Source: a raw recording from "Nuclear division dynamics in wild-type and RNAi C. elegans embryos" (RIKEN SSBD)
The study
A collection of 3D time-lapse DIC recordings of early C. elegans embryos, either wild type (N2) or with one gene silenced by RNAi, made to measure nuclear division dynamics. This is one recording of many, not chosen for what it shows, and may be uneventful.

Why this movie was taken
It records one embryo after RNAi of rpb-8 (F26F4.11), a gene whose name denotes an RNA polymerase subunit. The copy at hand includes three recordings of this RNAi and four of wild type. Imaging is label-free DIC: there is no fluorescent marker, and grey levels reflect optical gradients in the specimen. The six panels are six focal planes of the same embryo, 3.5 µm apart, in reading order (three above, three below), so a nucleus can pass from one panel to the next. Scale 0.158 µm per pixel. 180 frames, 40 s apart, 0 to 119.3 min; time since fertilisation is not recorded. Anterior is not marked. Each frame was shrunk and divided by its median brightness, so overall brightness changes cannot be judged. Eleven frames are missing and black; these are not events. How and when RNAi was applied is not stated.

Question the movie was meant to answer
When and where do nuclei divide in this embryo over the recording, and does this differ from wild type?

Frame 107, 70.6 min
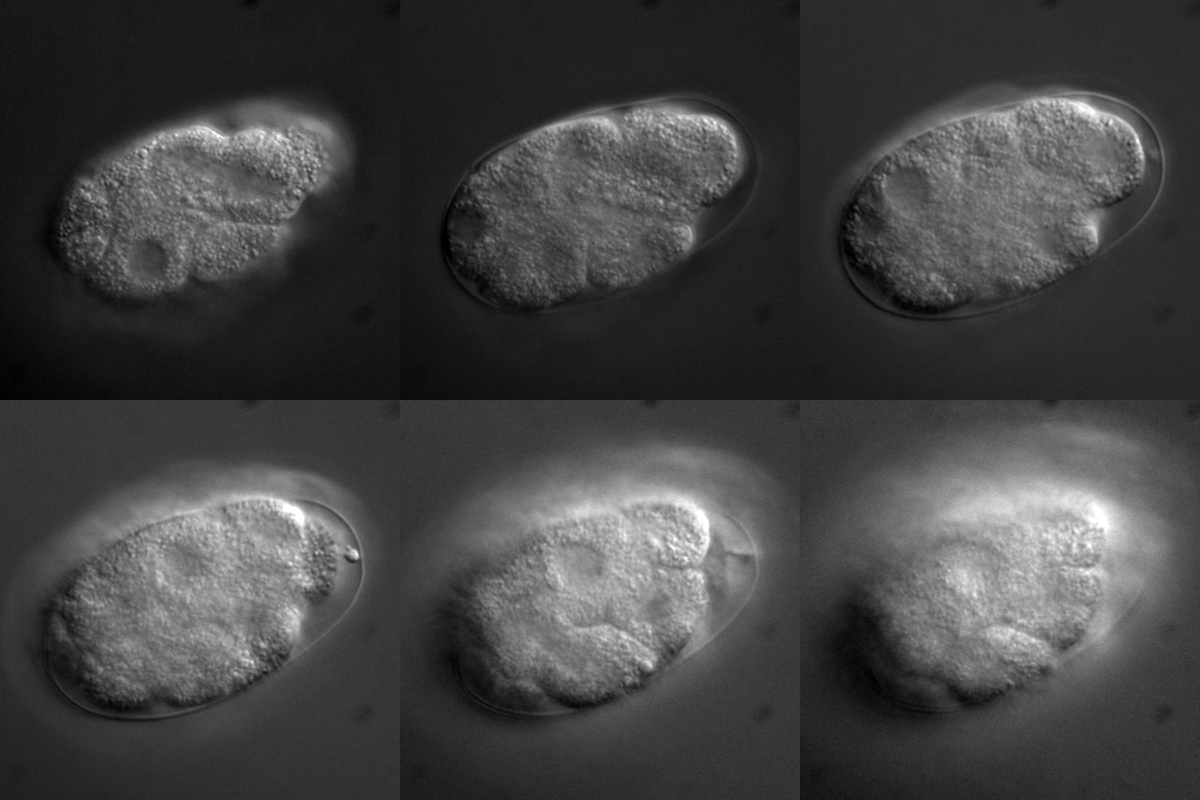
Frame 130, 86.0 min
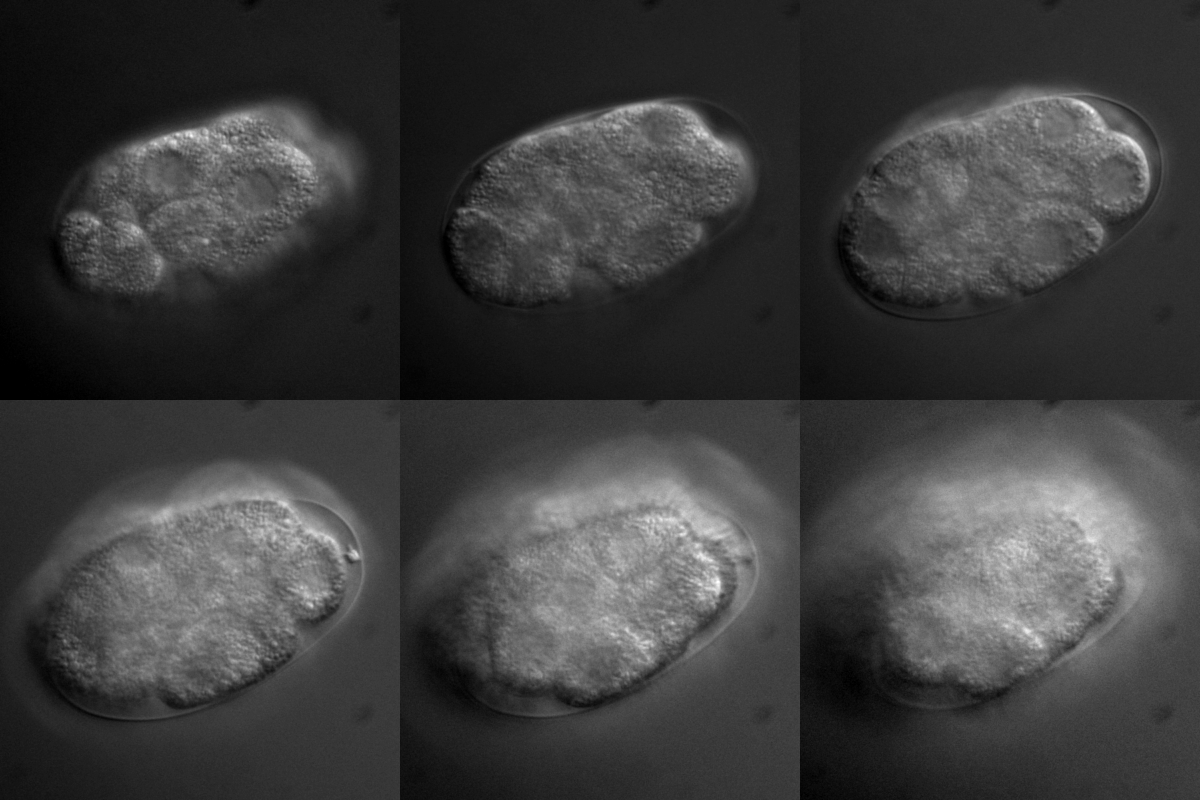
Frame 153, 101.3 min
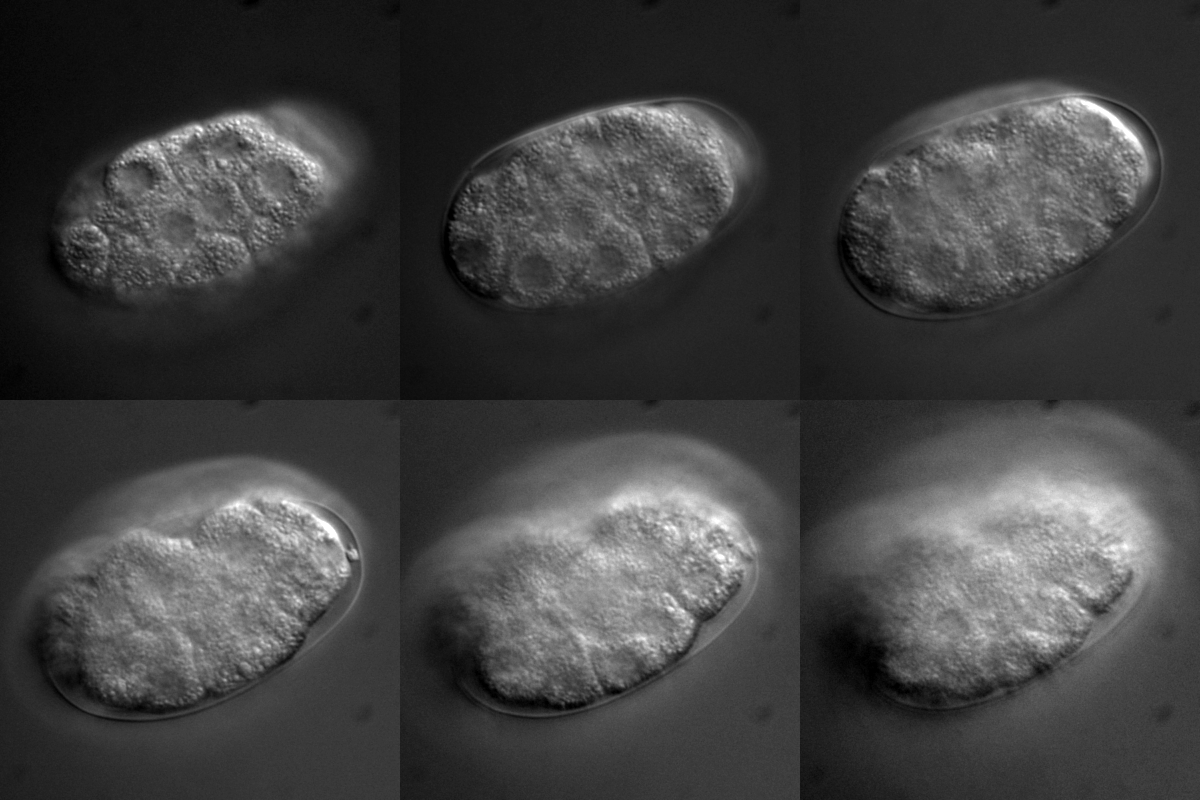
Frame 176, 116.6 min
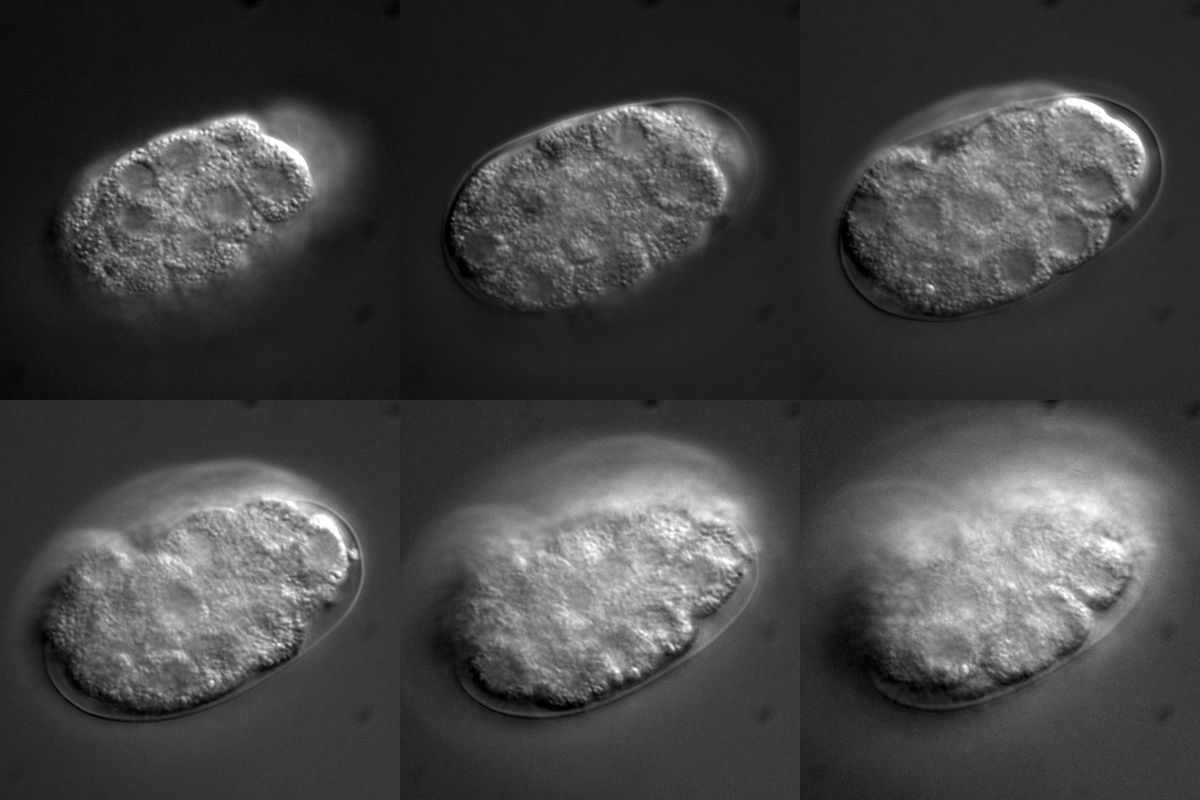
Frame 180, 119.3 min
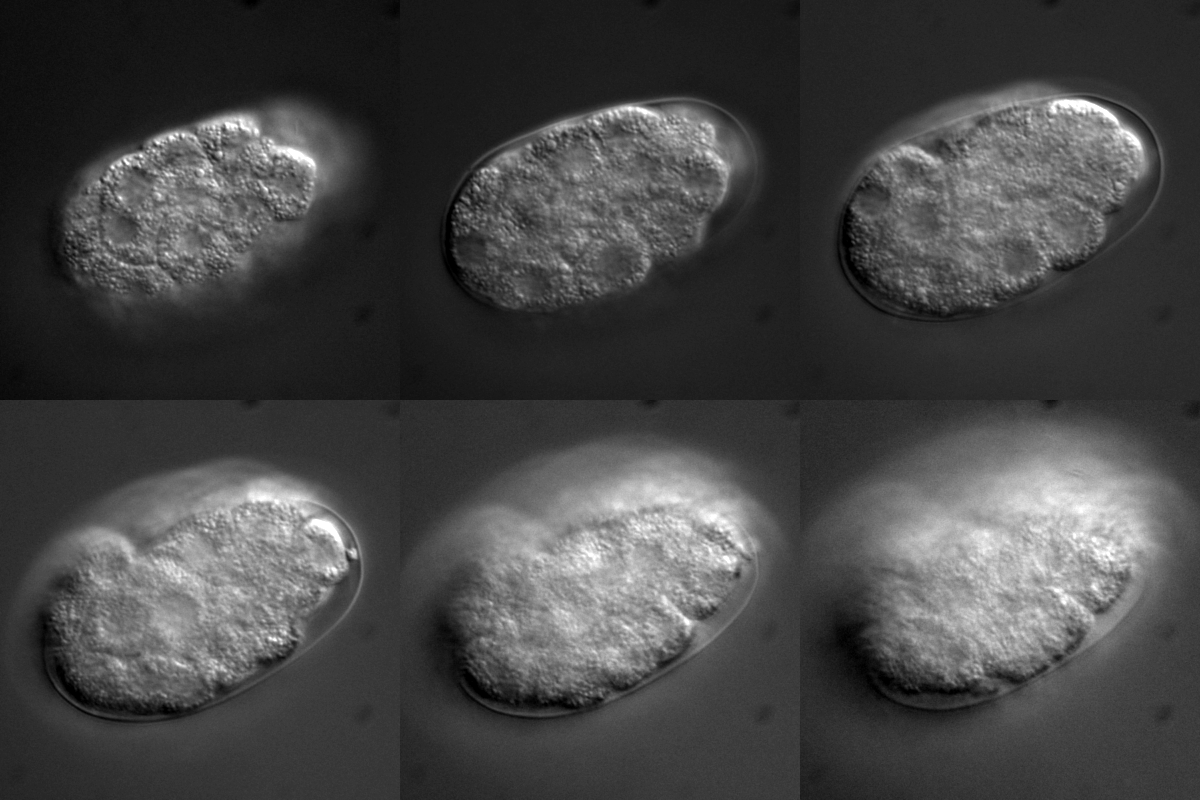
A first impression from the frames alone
Presumed E daughters pause for at least 38 min and their nuclei move inward despite rpb-8 RNAi. Seen: the presumed anterior E daughter keeps its nuclear disc while the neighbouring presumed MS daughter loses its own near 101 min. Its nucleus moves about 10 µm inward, and a likely sister nucleus also persists. Known: the long E cycle and gastrulation depend on zygotic programmes (PMC4152275, PMC4991786). Inference: enough transcription probably survived, through incomplete knockdown or stable maternal polymerase. Cell closure over the pair is not resolved, and inward nuclear movement may not equal ingression.

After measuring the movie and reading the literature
Gut precursor cells behave normally after rpb-8 RNAi
In three of three worm embryos treated to silence the RNA polymerase subunit gene rpb-8, the two gut founder cells still waited at least 35 minutes before dividing, much as in the one untreated embryo scored, and in two of the three one of their nuclei was tracked about 10 micrometres inward, but whether the treatment reduced the gene's activity was not tested.

The cause could not be tested: these films carry no measure of rpb-8 knockdown, transcription or hatching, and no strong Pol II-loss film was available as a positive control. What can be checked is the behaviour.

In C. elegans the gut comes from one cell, E. Its daughters Ea and Ep wait about 40 minutes before dividing and are the first cells to sink inside; both traits belong to the early E programme. RNAi of the catalytic Pol II subunit blocks gastrulation in 92.5% of embryos.

The identification holds. I followed EMS through its division at 58.7 min, P2 into C and P3, and E through its furrow at 80-81 min. Ea then stays as a smooth disc to the end of the film, at least 38.7 min, while a neighbouring MS daughter loses its disc at frame 153. Ea moves 11.5-12 µm inward and finishes 13-16 µm below the ventral surface, near mid-depth. Random tracks show the limits of the method: 4 of 40 moved as far in y and 12 of 40 matched Ea's mean contrast, but only 1 of 40 matched its minimum; the visible disc and agreeing forward and backward tracks carry the claim. Ep is less certain and moves only 3-5 µm. Neither division is seen.

Other films give the comparison. In the second embryo of the same day the daughters persist 45-48 min and Ea moves about 10 µm. In the 2004 embryo they persist 35-39 min, with little inward movement in a rolled view. In the one wild type scored they persist 36-40 min and move 6-8 µm. The pause is thus close to wild type in 3 of 3 RNAi embryos, and inward movement is measured in 2 of 3.

The simplest reading is ordinary development with enough Pol II activity left. General slowness alone does not fit: this embryo is slower than the wild type, but Ea outlasts an MS daughter by about 18 min, near the published wild-type gap of 19 min and beyond the 10 min of wee-1.1 mutants. That transcription continued, and why, is inference. Closure of neighbouring cells over Ea is not resolved.

The record does not mention this, and no paper on rpb-8 RNAi and the E lineage was found. The behaviour itself is known. The value is a caution: these three films should not be taken as transcription-null embryos.

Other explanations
1. General slowing rather than an E-specific pause. For: the AB cycle is about 16.7 min against about 12.7 in the wild type, and E 21 against 18 min. Against: Ea is undivided at 1.8 times its E cycle and about 18 min after an MS daughter divides; 071016_03, with a wild-type-length E cycle, also pauses 45-48 min. About 5% as sole explanation.
2. The cells are not Ea/Ep. Against: E was followed from EMS through its furrow, and positions recur in wild type. About 5% for Ea, 20% for Ep.
3. The nucleus moves inside a cell that stays at the surface. For: ventral closure is not resolved, and wee-1.1 mutants show pause and gastrulation are separable. Against: it ends 13-16 µm deep, near mid-depth. About 10%.
4. Tracker wander exaggerates the movement. For: 4 of 40 random seeds moved as far in y. Against: the disc is visible along the path, and forward and backward tracks agree. About 5%.
5. A mild rpb-8 effect such as delayed 2E division. 071016_03 is at the long end. Cannot be decided with three RNAi embryos and one scored wild type.
6. rpb-8 was truly depleted and is not needed this early. Not excluded (see novel case).

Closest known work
Nearest, PMC4152275 (opened): wild-type Ea/Ep cycle 40-42 min against MSa/MSp 22-24 min; Ea/Ep are the first cells to ingress; the wee-1.1 mutant shortens 2E to 32 min without blocking gastrulation. Same: the behaviour measured here. Differs: no polymerase RNAi.
PMC4991786 (opened): ama-1 and sig-7 RNAi give 92.5% and 86.15% gastrulation-defective embryos, scored by P4/Z2/Z3 position. Differs: another subunit, fixed embryos, opposite outcome.
PMC3583717 (not opened; abstract): mechanics of cell internalisation.
PMC1175842 (not opened; abstract): nucleus detection in 4D DIC movies.
Left as new: only that three embryos labelled rpb-8 RNAi show this normal pause. No result on rpb-8 RNAi and the E lineage was found.

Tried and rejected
Assigning ventral to the lower edge: rejected once the upper nucleus proved to be EMS. Automatic ventral-edge detection: the first version failed (zeros), and the second gave outliers in several frame and panel combinations. Mean tracker contrast and net displacement as stand-alone tests: rejected, since 12 of 40 and 4 of 40 random seeds match Ea. Texture tracking past mitosis drifts to neighbouring discs, so ends of cycles come from pictures plus the fall in contrast; the wild-type Ea track loses its target near f138 and changes position near f100-104. A late visual check of 071016_03 f150-174 and a look at 030305_01 were attempted but no pictures were shown, so no claim rests on them. Proving surface closure from membranes: not resolvable.

